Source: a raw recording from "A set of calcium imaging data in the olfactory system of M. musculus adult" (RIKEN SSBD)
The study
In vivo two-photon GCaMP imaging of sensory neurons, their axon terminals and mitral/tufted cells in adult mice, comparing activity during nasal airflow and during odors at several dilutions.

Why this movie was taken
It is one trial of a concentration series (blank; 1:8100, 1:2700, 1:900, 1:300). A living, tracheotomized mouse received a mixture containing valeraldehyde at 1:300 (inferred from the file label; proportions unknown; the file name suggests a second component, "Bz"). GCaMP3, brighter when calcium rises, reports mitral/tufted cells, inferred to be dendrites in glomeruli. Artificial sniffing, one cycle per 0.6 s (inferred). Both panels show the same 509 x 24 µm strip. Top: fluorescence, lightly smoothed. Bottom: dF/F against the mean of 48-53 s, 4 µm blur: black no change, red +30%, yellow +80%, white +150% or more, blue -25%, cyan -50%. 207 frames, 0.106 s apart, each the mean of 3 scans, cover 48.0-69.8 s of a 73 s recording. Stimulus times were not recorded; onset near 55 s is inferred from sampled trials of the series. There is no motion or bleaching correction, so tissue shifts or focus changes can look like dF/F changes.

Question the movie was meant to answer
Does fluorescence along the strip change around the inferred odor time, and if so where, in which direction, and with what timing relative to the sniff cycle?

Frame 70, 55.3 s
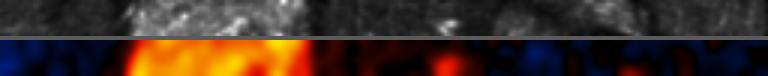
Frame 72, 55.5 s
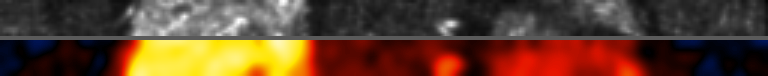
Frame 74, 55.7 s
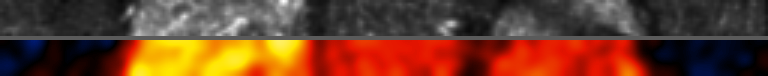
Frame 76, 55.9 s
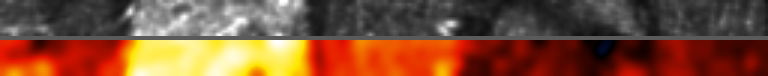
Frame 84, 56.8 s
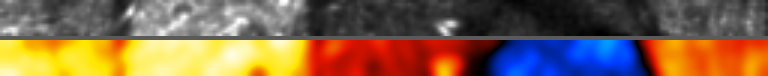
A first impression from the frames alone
One sniff of excitation turns into suppression without cycling. The tufts crest at about +35% at 55.6 s, return to baseline by about 56.0 s, and sink to about -20 to -30% by 56.8 s while both neighbors are raised. They lose their airflow rhythm with their level. The fall coincides with recruitment of the far end and the stretch beyond at 55.9-56.0 s, so the second wave may recruit the inhibition that shuts these dendrites down. Silenced or blocked receptor neurons remain possible (inference).

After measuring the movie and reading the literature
One smell-driven burst, then a glomerulus falls silent
In one trial with the strongest smell mixture, a patch of output-cell branches in a mouse's olfactory bulb brightened for a single sniff, then dimmed and stopped following the breathing rhythm until the clip ended about 14 seconds later, while weaker mixtures gave a slower, partial and at least partly reversible version.

What could not be tested comes first: no receptor terminals, GABA block, single components or repeated dilutions are available, so the cause remains open.

The dendrites here follow artificial sniffs before odor, in equal phase in both tufts and the gap between them. With the 1:300 mixture they reach +0.31 to +0.38 at 55.62 s, cross baseline near 56 s and lie at -0.18 to -0.33 at 56.78 s. Relative to the pre-odor rhythm this is 21 SD above, then up to 26 SD below. The next sniff response, due near 56.2 s, is missing, and rhythm gain stays within -0.01 to 0.04 to the end. Neighbors keep pulsing, in-plane shifts are at most 0.5 µm, and the dimmed pixels are those that followed the sniffs (r = 0.99; 0.93 after removing baseline brightness). The first reader's observation is confirmed. Scan averaging and blur could smooth its timing but not create it.

Excitation followed by suppression occurs in 4 of 4 odor trials and not in the blank, although at 1:8100 excitation is weak. Complete silence occurs in 1 of 4. In the other three trials rhythm gain falls to 0.10-0.48 and returns to 0.47-0.80 by 67-69.8 s. The blank has so little tuft rhythm that it cannot test rhythm loss.

Did the second wave cause it? Cannot tell. At 1:8100 the far end is hardly recruited, yet the tufts fall to -0.33; at 1:2700 the right region rises as early as at 1:300, yet the tufts keep responding. Both also lag the tufts by about 0.6 cycle in clean air, so the coincidence is partly ordinary sniff order. On the other side, suppression is deeper when far end, right and especially middle respond more (r = -0.86, -0.76, -0.89, n = 4), and the missing upstroke comes after their onset. Deconvolution cannot order the events, because the answer changes with the assumed decay.

I lean to loss of receptor drive (about 45%, inference): level and rhythm fall together and stay down after the middle has returned to baseline. Published glutamate imaging favors reduced input behind most M/T suppression, but rarely in excited glomeruli (PMC8059884). Bulb inhibition other than the second wave gets about 35%, the second wave about 15%. The stronger suppression at 1:8100 than 1:2700 fits no simple account.

Biphasic and suppressed M/T responses are known. What remains is the near-complete, lasting loss of an airflow rhythm after one boosted sniff, seen in one trial. The unread source, whose label 'Fig6-S6' matches, may already plot it.

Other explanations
1. Second wave (far end and right) recruits the inhibition: about 15%. Against: at 1:8100 the far end is hardly recruited (+0.10) yet the tufts reach -0.33; at 1:2700 right rises at 55.83 s, as in 1:300, yet the tufts give further sniff responses and reach only -0.17. Far end and right lag the tufts by about 0.6 cycle in clean air, so their rise during the tufts' fall is expected. For: across four trials tuft level correlates with far end r = -0.86 and right r = -0.76 (n = 4, driven largely by 1:300); right is recruited in 4 of 4; and the missing upstroke (about 56.15 s) comes after their onset (55.83-55.94 s), so timing permits it.
The deconvolution does not settle timing: with tau 0.4-0.5 s tuft activity is low by 55.83 s, with tau 0.25 s only by 56.04 s, and similar lows occur in ordinary sniff troughs.

2. Other bulb inhibition, from the middle or large left area, unseen glomeruli or within the glomerulus: about 35%. For: middle and left rise before the tufts peak; tuft level tracks the middle response (r = -0.89, rank -1.0, n = 4). Against: left is nearly constant (+1.9 to +2.2) while suppression varies threefold; middle is at baseline after 64 s while 1:300 tufts remain at -0.60.

3. Motion, focus, bleaching, display, averaging: about 3%; axial shift cannot be measured directly.

4. Indicator decay: fits the shape of the fall (tau 0.41 s; well-fitted offsets elsewhere 0.28-0.42 s) but not the sub-baseline level or its persistence.

5. M/T intrinsic afterhyperpolarization or depolarization block: the remaining few percent; not tested.

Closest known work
Nearest opened: PMC8059884. Same: adapting, suppressive and biphasic responses, dependent on odorant and concentration, in M/T glomeruli; M/T suppression usually with reduced glutamate. Differs: passages read do not describe loss of a pre-odor airflow rhythm after one sniff.
PMC11908152 (opened, passages): same, non-monotonic and suppressed M/T glomeruli across concentration, modeled by intra/interglomerular inhibition; differs, response windows of 1.2 s, not sniff by sniff.
PMC8474650 (opened, passages): same, polarity reversal in 18/500 output measurements; differs, between odor pulses rather than sniffs.
PMC6597857 (opened, passages): inhalation-linked suppression of M/T cells, also to clean air.
PMC7335155 (opened, passages): mixture antagonism in receptor neurons, not M/T dendrites.
PMC13116878 (opened, passages): airflow contributes to basal glomerular activity; summarizes Iwata 2017.
Not opened: Iwata 2017, Inagaki 2020; PMC7443284 and PMC3761593 unavailable.
Left as new: the near-complete, lasting loss of airflow rhythm after one boosted sniff, in 1 of 4 trials, not found in the passages read.

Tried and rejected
Rejected: in-plane motion, saturation and repeated frames, slow drift, stopped airflow, optical spill from neighbors (tufts fall while neighbors stay high; sniff-map match survives removal of baseline brightness), monotonic dose order (1:8100 exceeds 1:2700).
Withdrawn from my first version: that suppression does not grade with neighbors (r = -0.76 to -0.89 for far end, right and middle, n = 4); that the tufts were provably shut before the second wave (depends on tau); that shifts were below 0.2 µm (up to 0.5 µm).
Blank is imperfect: other areas brighter, tuft rhythm 0.056 instead of about 0.20, pre-odor decline, and the middle region rises +0.22 from about 55.5 to 61 s. It shows no suppression but, with so little rhythm, cannot test loss of rhythm.
Processing: frames average 3 scans (0.106 s) and the color map blurs 4 µm; these may smooth the onset and mix tuft with gap, but cannot make a 14 s decrease beside rising neighbors. Baseline choice (48-53 s) is not responsible, since the gray panel shows the same. Decoding of colors and a check decay fits are approximate; several weak-response fits failed and were not used. The clip ends at 69.8 s, so recovery at 1:300 is unknown. A check failed on a coding error and was rerun as a check.

